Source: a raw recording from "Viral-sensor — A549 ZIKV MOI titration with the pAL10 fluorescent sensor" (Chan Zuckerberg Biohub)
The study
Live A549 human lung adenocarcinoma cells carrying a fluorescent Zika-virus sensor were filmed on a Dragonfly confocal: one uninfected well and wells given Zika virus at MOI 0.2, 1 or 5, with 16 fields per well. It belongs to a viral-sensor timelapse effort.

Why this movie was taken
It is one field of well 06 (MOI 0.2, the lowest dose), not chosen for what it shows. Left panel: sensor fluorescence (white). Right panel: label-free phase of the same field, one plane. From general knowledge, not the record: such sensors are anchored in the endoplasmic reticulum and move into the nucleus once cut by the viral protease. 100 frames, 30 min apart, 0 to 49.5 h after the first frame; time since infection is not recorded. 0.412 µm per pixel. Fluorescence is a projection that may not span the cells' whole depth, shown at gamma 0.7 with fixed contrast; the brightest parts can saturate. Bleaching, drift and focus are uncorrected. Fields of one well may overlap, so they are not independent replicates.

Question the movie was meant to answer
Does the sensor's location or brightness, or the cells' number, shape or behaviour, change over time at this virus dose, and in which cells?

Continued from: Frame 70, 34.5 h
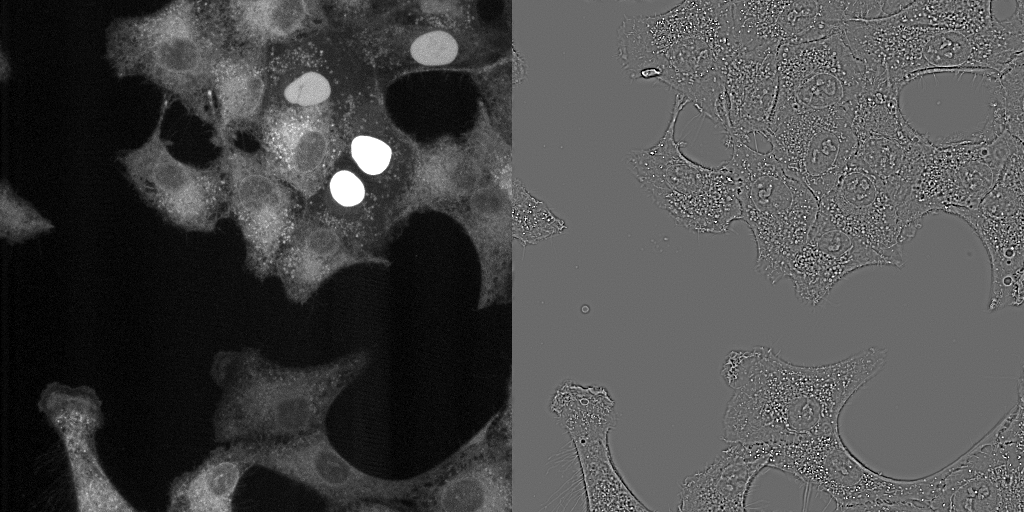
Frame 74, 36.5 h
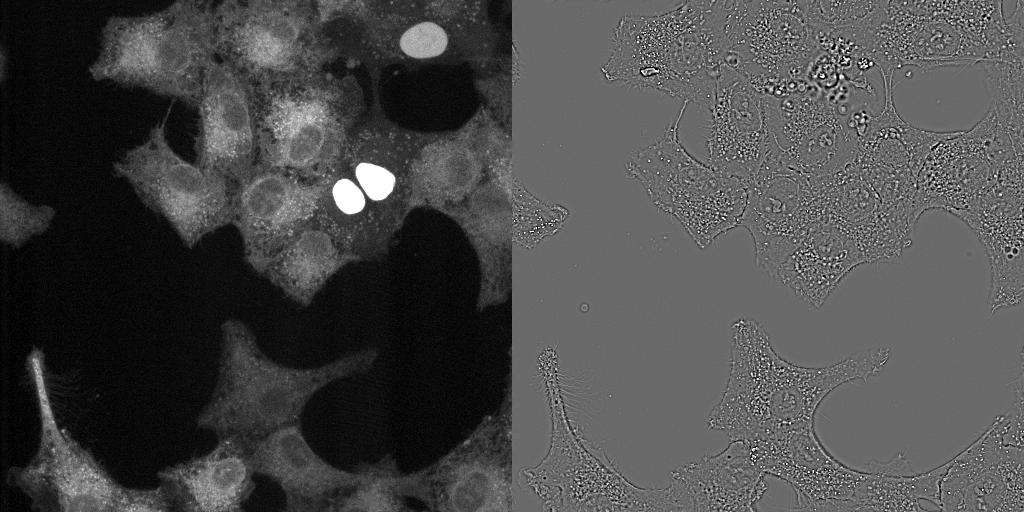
The third infected cell, which I had read as levelling off, has abruptly died. At 35.0 h its nucleus was still filled and creased. By 35.5 h that fluorescence is gone, and phase shows a blistered cluster of round bodies just above its site, which loosens and scatters by 36.5 h. Losing nearly all its freed sensor within 30 min suggests the plasma membrane ruptured, though the remains may also have lifted out of the fluorescence depth. Late apoptosis and direct lysis both fit. Virus-induced death is plausible, but a single cell cannot prove it.

Death came about 8 h after filling began, while the two brighter, saturated nuclei persist, almost touching, the upper one more angular. Nuclear sensor level therefore does not simply predict time of death. The right-hand filled nucleus holds steady.

The bright puncta-bearing neighbour spreads into the vacated area, and its nucleus, like the left-hand ones, stays rimmed and dim. The lower-left cell collapses by 35.0 h, re-extends, then thins to a fibre-anchored stalk.

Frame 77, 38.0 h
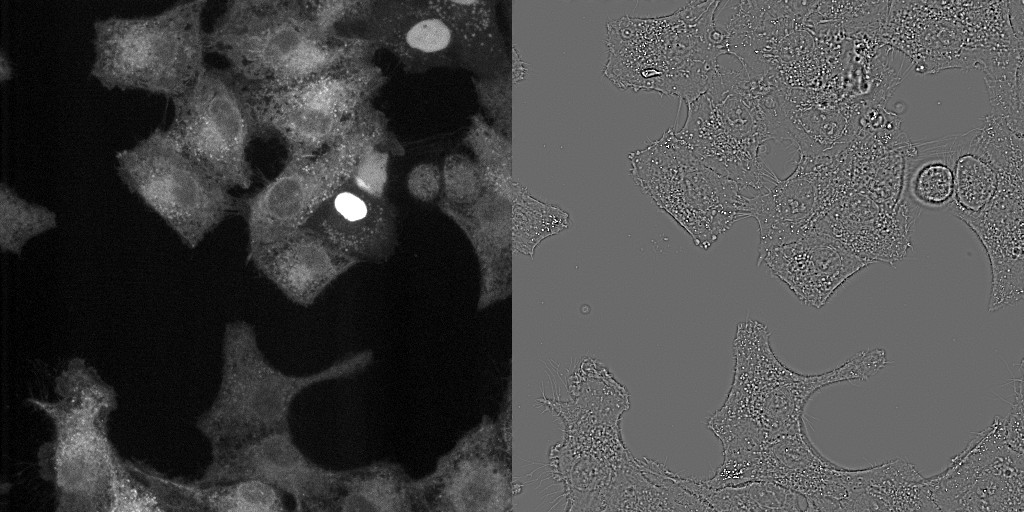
The upper of the two saturated infected nuclei, the first to fill, is failing. Its outline turns jagged by 37.0 h and deeply notched by 37.5 h; by 38.0 h the saturated signal has given way to a dimmer, nearly uniform patch with one bright streak at its edge, while the surrounding dim cytoplasm draws in. The envelope probably collapsed and released sensor into a shrinking cell. Early cell death is likely, about 26 h after its filling began, but phase shows no blistering there yet. The lower nucleus stays smooth and saturated in dim, punctate cytoplasm, so the leak was not shared, as expected of two separate cells.

The adjacent right-hand cell, dim-nucleated at 36.5 h, divides: by 37.5 h it is rounded around a dark central zone, probably chromosomes excluding sensor, and by 38.0 h it is two rounded daughters. Contact with the infected pair has therefore not blocked its mitosis.

The upper-right filled nucleus and the dim left-hand nuclei hold steady. The lower-left cell has replaced its stalk with a broad ruffled front by 37.5 h.

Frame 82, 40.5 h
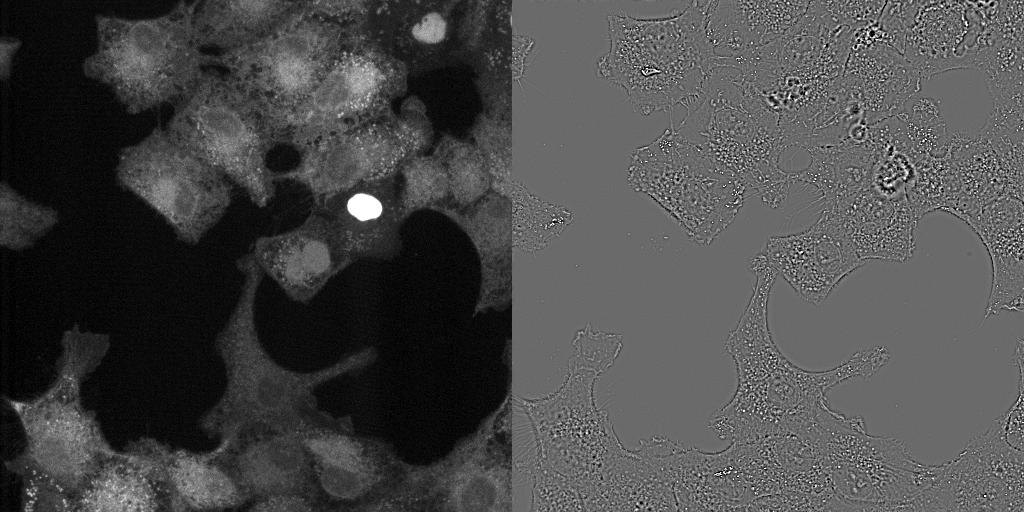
Death claims the upper saturated cell while a new cell begins to show Zika protease activity. By 38.5 h its sensor is condensed into a compact bright mass among blistered bodies; this fragments, shrinks to a speck by 40.0 h and is gone by 40.5 h, leaving phase debris. Fragmentation favours apoptosis, though lysis may follow it. The lower saturated cell survives intact.

The free-edge cell below that survivor starts filling: its nucleus loses its dim, rimmed look by 39.0 h and is a smooth, bright oval by 40.5 h. Filling began too soon after the death for virus released then to explain it; earlier shedding from living cells is likelier.

The upper-right filled nucleus becomes notched from about 39.5 h, as the dead cell's nucleus did. Beside it, another filled nucleus at the field edge disappears by 40.0 h as blistered bodies appear at the same place, probably another death. At the lower-left edge, a cell with dim cytoplasm and coarse puncta comes into view; it resembles the filled cells, but its nucleus lies outside the field.

The two daughters flatten and bridge to the island without obvious nuclear filling.

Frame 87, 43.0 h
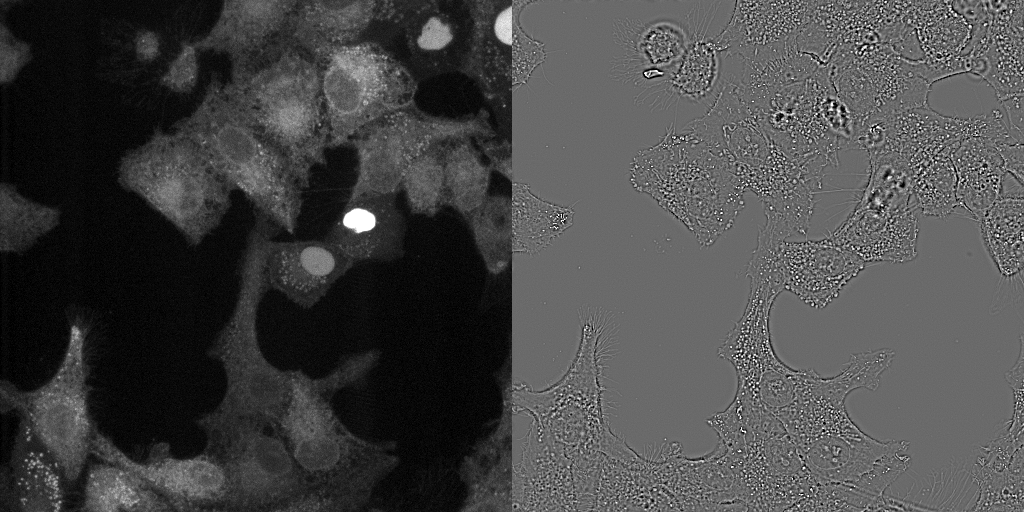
The free-edge cell's Zika protease activity now looks secure: its nucleus goes on brightening into a smooth, saturation-free oval while the ER signal around it fades, as expected of tethered sensor being cut and imported. Its puncta spread into a ring around a rounded zone beside the nucleus, the third infected cell to show this, which strengthens the guess of virus-remodelled membrane.

The saturated survivor keeps its sensor, but its nucleus flattens by 42.5 h and becomes notched by 43.0 h, as its dead neighbour's did before collapse. Notching alone does not mean imminent death, since the upper-right filled nucleus has stayed indented for about 3.5 h. Another very bright nucleus enters at that edge, its onset unseen.

The upper-left cell detaches by 42.0 h, rounds by 42.5 h and is two rounded bodies by 43.0 h, most likely mitosis. Other readable neighbours keep dim nuclei. The central cells pull from the right-hand ones, leaving tethers, while the lower-left cell repeatedly extends and collapses its ruffled front.

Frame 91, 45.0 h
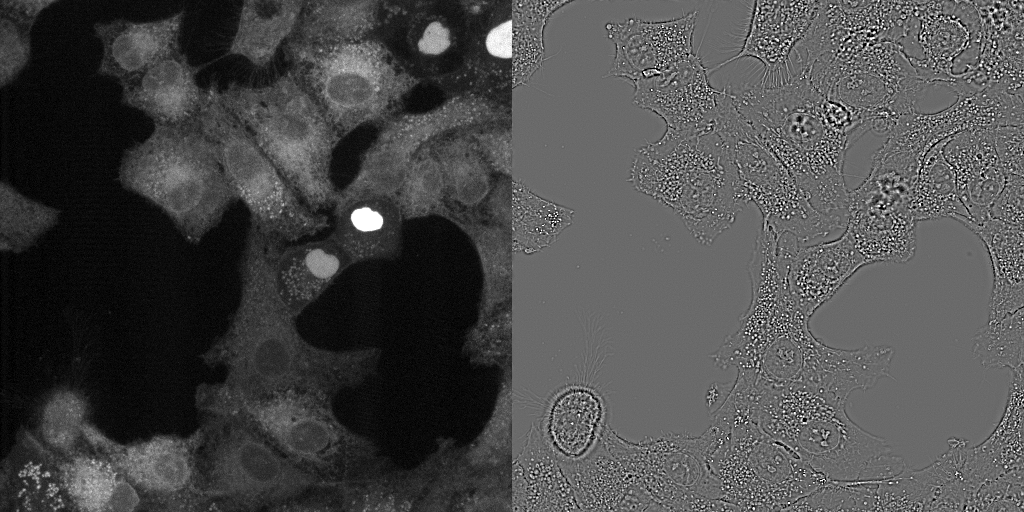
The newest infected cell's nucleus is now being deformed too. The free-edge nucleus was a smooth oval at 43.0 h, becomes indented by 44.0 h and is heart-shaped by 45.0 h, while still gaining sensor as puncta crowd the rounded zone beside it. Virus-remodelled membrane pressing on it would fit, but the cell also narrows against its neighbours, so mechanical squeezing remains possible. The saturated survivor persists, and its outline smooths again by 45.0 h, so its notching has not led to collapse. Both upper-right filled nuclei also persist, and no new nucleus clearly fills.

Division continues around them. The upper-left pair are spreading by 43.5 h and show rimmed, dim nuclei by 45.0 h. A lower-left cell rounds at 43.5 h around a sensor-poor zone and then flattens, probably mitosis. Above it, the cell with the mobile front thins to a spike, then abruptly rounds on retraction fibres by 45.0 h; its whole body contracts without blistering, which favours mitotic entry over death. An upper-edge neighbour also draws in on retraction fibres at 45.0 h around a sensor-free zone, probably entering mitosis. The central cells advance to meet the survivor, enclosing a gap.

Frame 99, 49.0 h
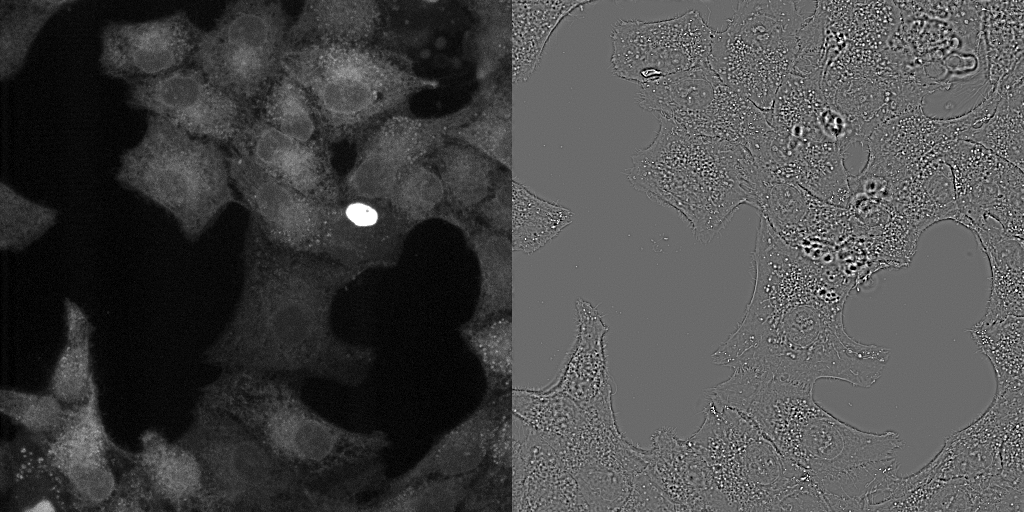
Death now follows in the newest infected cell, about 7 h after filling began, similar to the roughly 8 h in the cell lost at 35.5 h. The free-edge cell and its indented nucleus shrink by 45.5 h; by 46.0 h the sensor is gone and phase shows blistered remains, favouring apoptosis, although lysis may follow. At the upper right, the notched nucleus shrinks and dims, its brighter neighbour breaks up by 48.5 h, and both vanish by 49.0 h amid large blebs, probably two deaths. The saturated survivor, filling since about 16 h, stays smooth and spreads into vacated space, so sensor accumulation does not set survival time.

Apparently uninfected neighbours keep dividing. The lower-left rounding was mitosis: two bodies appear at 45.5 h, then spread. The upper-edge cell is a rounded body at 45.5 h and has respread with a rimmed, dim nucleus by 46.0 h, consistent with division. A central cell rounds around a sensor-excluding zone by 46.5 h, splits by 47.0 h, and its daughters rebuild rimmed, dim nuclei from 47.5 h. In the dim, punctate cell at the lower-left edge, a very bright object appears from 47.5 h, probably the rim of a filled nucleus.

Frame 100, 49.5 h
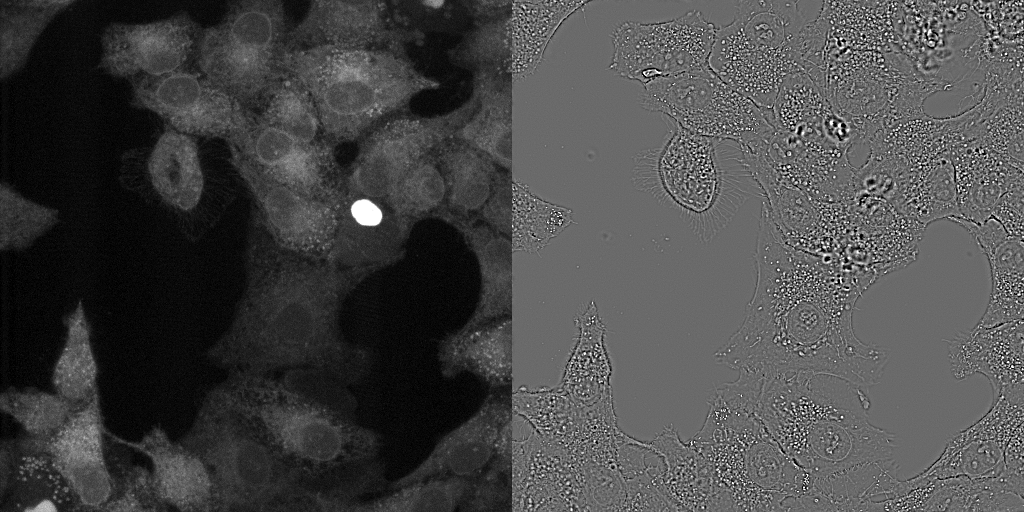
An apparently uninfected cell enters mitosis as the movie ends, so division continues beside infected and dying cells. The left-hand island cell, still spread at 49.0 h, is now a compact oval on radiating retraction fibres that mark its former footprint. A narrow sensor-free slit at its centre is probably the chromosome plate seen edge-on, with ER excluded from it. It has neither a filled nucleus nor blisters, which argues against infection-linked death.

The saturated survivor keeps a smooth nucleus within flat, dim cytoplasm. Other readable nuclei stay dim; their sharper rims probably reflect focus. The bright object at the upper edge is too truncated to call a filled nucleus; the lower-left one is likelier, since its cell has the dim, punctate cytoplasm of the filled cells. A right-hand cell pushes a ruffled front into the gap.

Overall, this field shows sensor filling in scattered cells at staggered times, often followed by death, while neighbours divide and migrate. No nucleus fills in two uninfected fields of the same experiment, which supports a viral cause. Spread by progeny virus is plausible, but slow original infections remain possible without the infection time.

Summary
The sensor is tethered in the ER. Zika's NS2B-NS3 protease should cut the tether, letting the fluorescent part enter the nucleus, so nuclear filling reports viral protein production rather than entry. At 0 h all readable nuclei were dim and rimmed by ER. An upper-right cell divided at 8.0-8.5 h, and one daughter's nucleus outshone its cytoplasm by 13.0 h; a second filled nucleus, in another cell, was in view from about 16.0 h. Both were saturated by 20.0 h, within dim, punctate cytoplasm. Others began filling at about 27.5, 30-31 and 39-40 h. Several filled cells then probably died, losing their sensor as blistered remains appeared: one at 35.5 h, the upper saturated cell between 38.0 and 40.5 h, an edge cell at 40.0 h, the free-edge cell by 46.0 h, and probably two upper-right cells by 49.0 h. The second saturated cell survived to 49.5 h. Dim-nucleated neighbours kept crawling, dividing and filling vacated space. The staggered onsets fit spread by progeny virus, but slow original infections could produce them too.

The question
The movie answers partly. Sensor location and brightness clearly changed, but only in scattered cells: all readable nuclei are dim at 0 h, two are saturated at 20.0 h, two more have filled by 31.0 h, and one saturated survivor remains at 49.5 h. Filled cells often developed misshapen nuclei and died (35.0-35.5, 37.0-40.5 and 45.0-46.0 h). Most neighbours kept dim nuclei, migrated and divided (20.0-20.5, 37.5-38.0 and 46.5-47.5 h), so cell number rose despite deaths. Two uninfected fields of the same experiment showed no progressive nuclear filling, though perinuclear puncta appeared there too, so filling rather than puncta points to virus. One field cannot show dose dependence or prove that virus caused the deaths: infection time and an independent viral marker are lacking, and some onsets occurred out of view.

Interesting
1. Survival is uncoupled from sensor accumulation. Two cells died about 7-8 h after filling began, the upper saturated one after about 26 h, and its partner was alive after more than 33 h. Cells may differ in viral load or death threshold. The contrast is clear but rests on few cells; tracking many cells with caspase and membrane-integrity dyes, with and without caspase inhibitors, would test it.

2. A rounded zone ringed by puncta forms beside filled nuclei, which often become indented (31.0 and 43.0-45.0 h). In other human cells Zika gathers ER into a ring-shaped compartment beside the nucleus [PMC13517270]. Such a compartment could be pressing on the envelope, but crowding could do the same, and the first nucleus was already lobed at 15 h. I am moderately sure of the association and unsure of its cause. Double-stranded RNA and NS3 staining, with correlative electron microscopy, would help.

3. The bright puncta-bearing neighbour of the filled pair stayed dim for many hours of proximity while the free-edge cell later filled. Interferon protection, low exposure or chance could explain this; confidence in any mechanism is low. JAK inhibition, an interferon-response reporter and end-point viral RNA staining would distinguish them.

